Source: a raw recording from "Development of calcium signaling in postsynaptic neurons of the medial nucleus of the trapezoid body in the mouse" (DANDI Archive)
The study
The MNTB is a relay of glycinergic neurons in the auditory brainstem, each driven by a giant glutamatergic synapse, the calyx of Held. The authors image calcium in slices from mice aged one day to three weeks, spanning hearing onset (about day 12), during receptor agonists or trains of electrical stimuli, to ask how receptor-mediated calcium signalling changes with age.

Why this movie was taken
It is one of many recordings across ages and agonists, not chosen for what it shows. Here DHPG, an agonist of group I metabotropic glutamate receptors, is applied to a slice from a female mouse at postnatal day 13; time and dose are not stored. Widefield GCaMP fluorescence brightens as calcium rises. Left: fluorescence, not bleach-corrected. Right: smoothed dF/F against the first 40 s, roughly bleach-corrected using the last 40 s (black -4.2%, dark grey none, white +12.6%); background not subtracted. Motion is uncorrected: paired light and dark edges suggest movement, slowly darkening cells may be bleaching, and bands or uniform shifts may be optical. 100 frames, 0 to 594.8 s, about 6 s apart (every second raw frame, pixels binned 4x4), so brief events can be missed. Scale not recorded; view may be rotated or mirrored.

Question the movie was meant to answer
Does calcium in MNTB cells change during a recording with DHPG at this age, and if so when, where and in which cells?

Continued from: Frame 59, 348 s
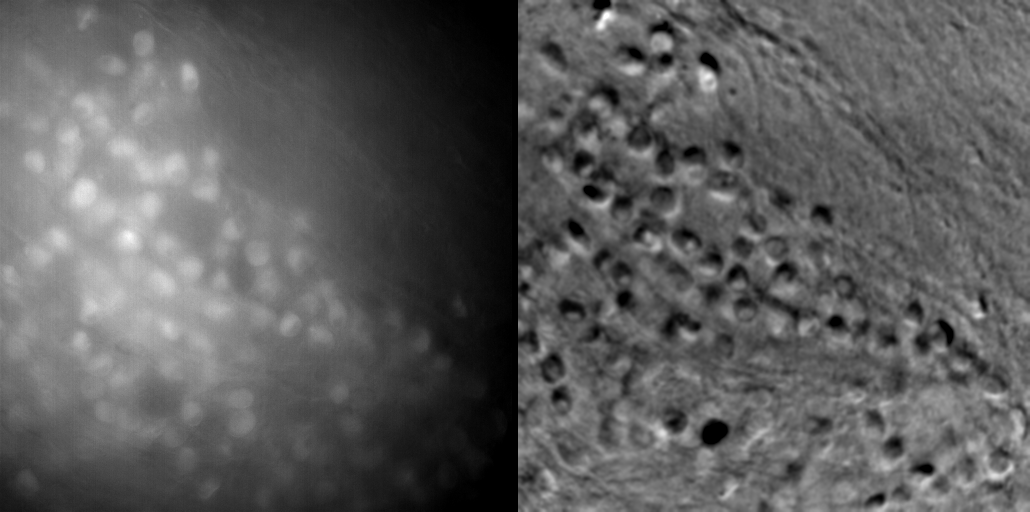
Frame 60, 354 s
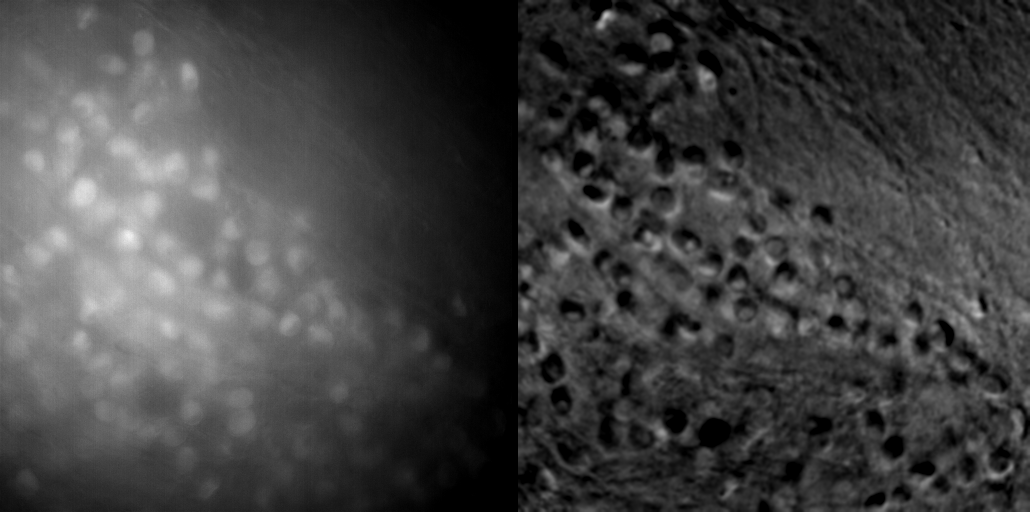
The MNTB neurons show no calcium response between 348 and 354 s. The signal falls by several percent toward two opposite edges within one interval, in somata, trapezoid-body axons and cell-poor tissue together, while neurons midway between them change far less. Calcium clearance by pumps and ER uptake would lower individual cells that had first risen, and none had, so this is the recurring optical flicker again.

The oval soma now looks slightly larger and its neighbour almost wholly dark, as do several other somata near that edge. They were already darker than their surroundings, so the shared dimming probably just pushes more of each cell to the display floor; it is not evidence of swelling or of new neurons losing calcium. The small bright spot beside the neighbour dims but keeps its contrast, as do the pale somata farther into the nucleus. The central crescents are unchanged, so the slice has not obviously moved again, and nothing here favours DHPG-driven ER release.

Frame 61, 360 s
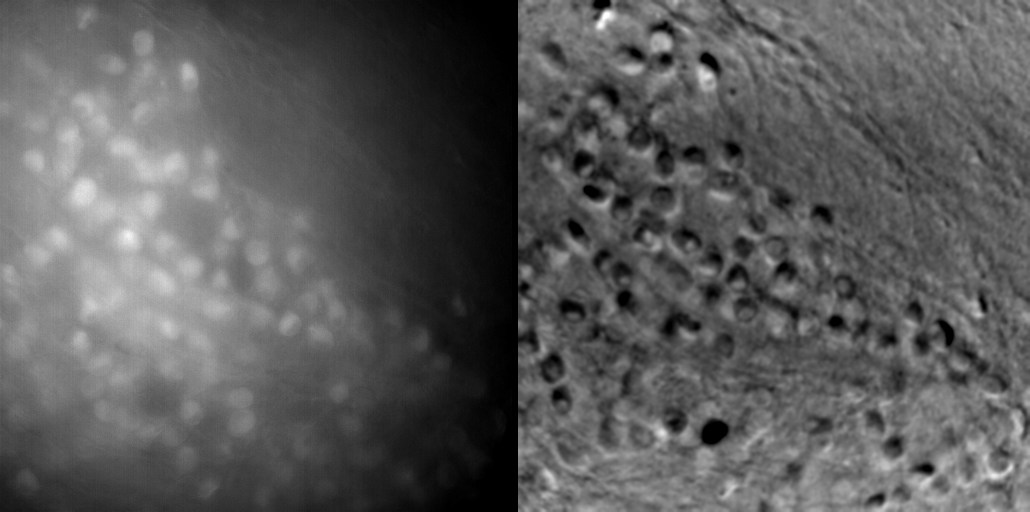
The MNTB neurons show no calcium response between 354 and 360 s. The dimming near the two opposite edges reverses within one interval, lifting somata, trapezoid-body axons and cell-poor tissue together, while neurons midway between them barely change. IP3-driven ER release should raise responding cell bodies above their surroundings, and none newly does so.

The reversal supports the optical reading of the previous step. The oval soma's neighbour and several others near that edge regain grey, graded interiors, so they had been pushed to the display floor and had not lost calcium or GCaMP. The oval soma looks slightly smaller again, arguing against swelling, but stays fully dark, as its lasting local loss predicts.

The pale somata and bright-rimmed cells near the edge brighten with the tissue around them, adding no support for DHPG. The crescents keep their shape and direction, so the slice has not obviously moved again.

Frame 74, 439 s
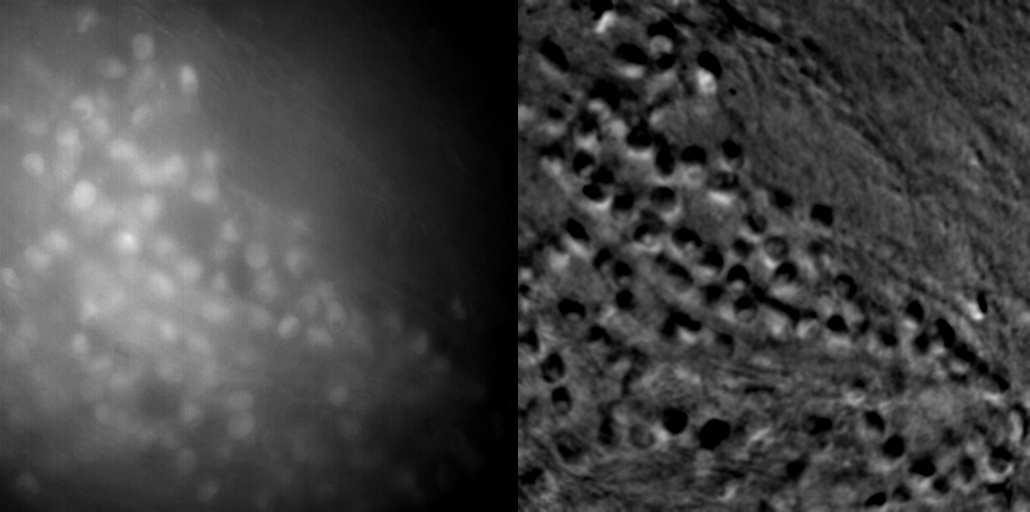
The MNTB neurons show no DHPG-like calcium rise between 360 and 439 s; their bodies keep shifting and many look darker in dF/F. Dark crescents widen gradually on one side of the somata while pale rims strengthen on the opposite side of several, and the raw cell outlines move toward their pale side by about a tenth of a soma diameter. This is slow displacement; IP3-driven ER release should instead fill responding cell bodies.

Tissue toward two opposite edges dims at 397 s and has recovered by 403 s, while the middle of the nucleus does not dim, so that is the optical flicker. Mid-field dF/F separately slides from about 2% at 379 s to baseline at 439 s, when a further edge dimming lowers axons, cell-poor tissue and somata together. No structure leads the slide, so imperfect bleach correction or illumination could account for it.

The oval soma's neighbour darkens with these steps, but it is also losing contrast against the tissue around it: in the raw fluorescence it has all but disappeared by 439 s. That is a local loss in its own right, probably from defocus or displacement; nothing here shows that its calcium fell. A small response could be hidden beneath the somatic darkening.

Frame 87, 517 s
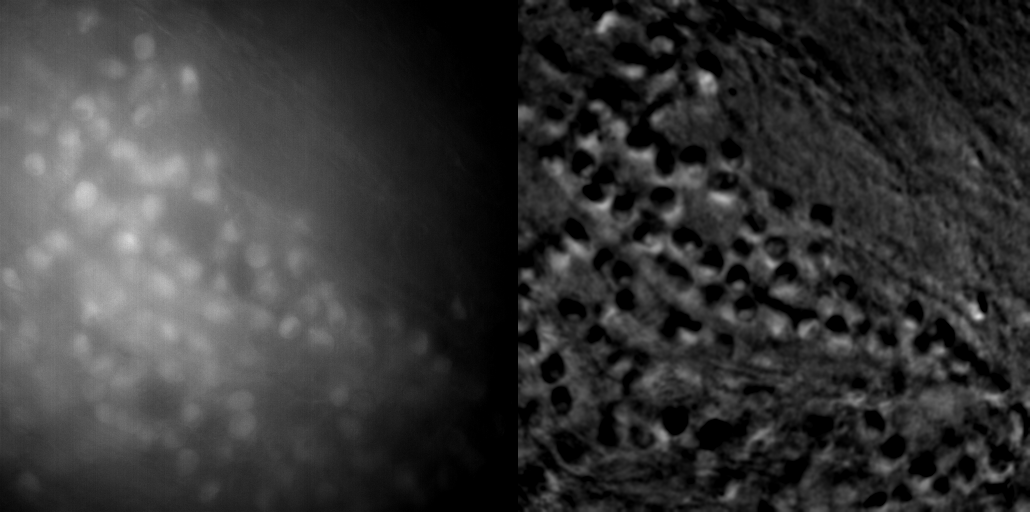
The MNTB neurons show no DHPG-like calcium rise between 439 and 517 s. IP3-driven ER release should lift whole cell bodies above their surroundings, but the somata keep the same dark crescents and opposite pale rims. The pale rims beside dark crescents stay attached to the same cells and neither flare nor decay, so they still read as displacement.

Slow change continues along the border with the fibre-rich tissue, where the dark sides of neighbouring somata thicken slightly and merge into a nearly continuous strip by about 481 to 493 s. Further drift, with some bleaching or defocus, explains this better than a shared fall in resting calcium.

Axons, somata and cell-poor tissue lighten at 451 s, then dim sharply toward two opposite edges by 517 s, while the middle of the nucleus changes less. This is the recurring optical shift; the additional somata driven dark near those edges have not demonstrably lost calcium, and weak responses there would be hidden.

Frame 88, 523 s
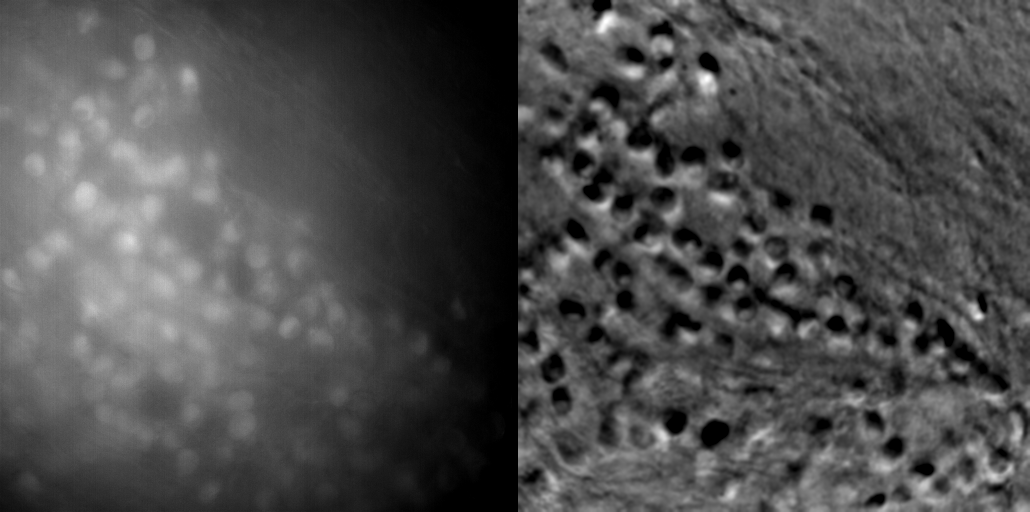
The MNTB neurons show no cell-specific calcium response between 517 and 523 s. Trapezoid-body axons, cell-poor tissue and somata toward two opposite edges brighten by 4 to 5% within one interval, and the middle of the nucleus rises about 1.5% at the same moment. The central step is one of the fastest in the recording and is shared by somata and the tissue between them. IP3-driven ER release in responding neurons should lift their bodies above their surroundings, and none newly does so, so a change in illumination, together with reversal of the edge dimming seen at 517 s, is the simplest reading.

The reversal separates two groups of dark cells near those edges. Many somata regain grey interiors or pale rims, so they had only been pushed to the display floor. The oval soma and a few others stay almost wholly dark against lighter tissue, which points to local loss from defocus, displacement or bleaching. The oval soma's neighbour also remains mostly dark and no longer stands out in the raw fluorescence, so it has a local loss of its own.

The crescents keep their direction and the raw outlines hold their positions, so the slice has not obviously moved again.

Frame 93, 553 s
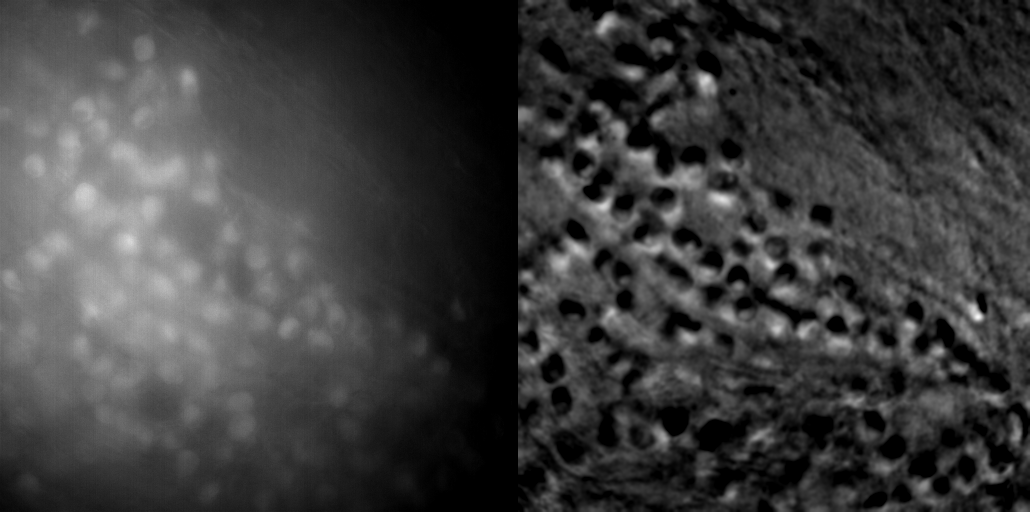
The MNTB neurons show no DHPG-like calcium rise between 523 and 553 s. No soma lifts as a whole above its surroundings, as IP3-driven ER release should make it do. The central crescents and their pale rims keep their shape and direction, so the displacement is holding.

Tissue toward two opposite edges flickers mildly up to 547 s, when it is lighter than at 523 s, then darkens by several percent within one 6 s interval. Somata, trapezoid-body axons and cell-poor tissue fall together while mid-nucleus neurons change much less, so this is the recurring optical shift and not inhibition or calcium clearance. Somata near those edges look larger and merge only because their surroundings also reach the display floor.

The oval soma's neighbour stayed almost wholly dark at 535 and 547 s, despite lighter tissue around it. That strengthens the case for its own local loss, probably from defocus, displacement or bleaching. Weak responses near the edges would now be hidden.

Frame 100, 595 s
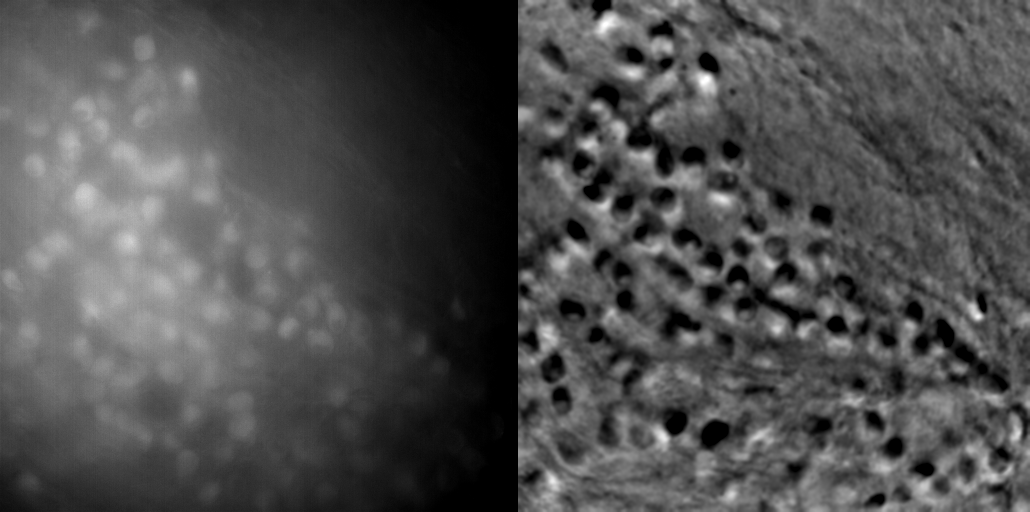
The MNTB neurons show no DHPG-like calcium rise between 553 and 595 s, and the recording ends without a convincing cell-by-cell one. Somata, trapezoid-body axons and cell-poor tissue toward two opposite edges brighten and dim together several times and end pale, while the central neurons keep the same crescents. ER release in individual neurons should instead lift their bodies above their surroundings.

At 595 s many edge somata regain grey interiors, so they had not lost calcium or GCaMP. The oval soma stays fully dark and its neighbour mostly so, supporting lasting local loss, probably from defocus, displacement or bleaching.

This does not show that group I receptors are silent at this age. In other work they still depolarise MNTB neurons and raise their firing into adulthood (reviewed in PMC7674593), so their calcium signal could be small or diffuse while their electrical effect persists; that is a guess. DHPG's arrival is unknown, this recording contains no positive control, and drift or 6 s sampling could hide small or brief responses. Bleach correction from the last 40 s could also mask a slow, nucleus-wide change.

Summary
MNTB principal neurons relay calyx of Held input as glycinergic inhibition. DHPG bypasses that synapse: group I receptors depolarise MNTB neurons in other work (reviewed in PMC7674593), and in other neurons act through Gq and IP3 to release ER calcium.

No convincing cell-by-cell rise appeared. The main slow event was a shared one: away from the flickering edges, dF/F climbed from about 1.6% below baseline at 162 s to 3.9% above it at 222 to 246 s, fell just below baseline by 288 s, mostly between 276 and 288 s, and partly rebounded to about 2% by 324 s. Somata, neuropil and cell-poor tissue changed together, and most central somata lagged their surroundings slightly. The slice meanwhile drifted from about 36 s, slipped partly back at 204 to 222 s, then moved on, reaching a quarter to a third of a soma diameter by 595 s; it left same-sided crescents and refocused some cells while blurring others. The oval soma lost contrast gradually, then abruptly between 234 and 258 s. Repeated brightening and dimming toward two edges crossed all structures, so it was optical.

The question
The movie answers only partly. It shows no large, synchronous rise confined to MNTB somata: in the middle of the field, almost no measured soma gained more than about 1% over its surroundings during the shared rise. In an AMPA recording from the same mouse, many somata gained 2 to 4%, so such a response would probably have been visible.

It does not exclude a diffuse response. In this study's day-7 DHPG recording, a rise of about 13% lasting about three minutes filled somata and surrounding tissue almost equally; at day 14 a smaller, prolonged rise was strongest in fibre-rich tissue. The 162 to 288 s rise here could be a weak relative of these or a lamp change. The abrupt steps favour light for at least part of it; nothing settles the rest. DHPG's arrival and dose are unknown, drift or 6 s sampling could hide weak or brief responses, bleach correction could distort slow changes, and one slice cannot show an age effect.

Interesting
1. The shared rise at 162 to 288 s is the best-timed candidate, but has no cellular signature. If real, calcium rose in dendrites, axons, glia or out-of-focus neurons as well as somata. Confidence is low. A calcium-insensitive reference channel, timed DHPG, mGluR1/5 antagonists and a final positive control would test it.

2. The oval soma lost its signal and never recovered; its neighbour faded more slowly from about 90 s and was indistinct by 439 s. Membrane damage with GCaMP leakage is possible, but nearby somata became clearer as the oval cell vanished and the slice was moving, so defocus is more likely. The loss is certain; its cause is not. Refocusing through depth, with a cell-impermeant death dye, would test this.

3. A flank soma brightened from about 204 s, peaked at 234 to 246 s and lost most of its excess by 288 s, in step with the shared rise but without its neighbours gaining similar excess. If real, only some neurons may keep strong group I calcium signalling or filled stores. Confidence is low, because the slice moved as it rose. Motion-corrected, faster, volumetric imaging would separate a response from refocusing.

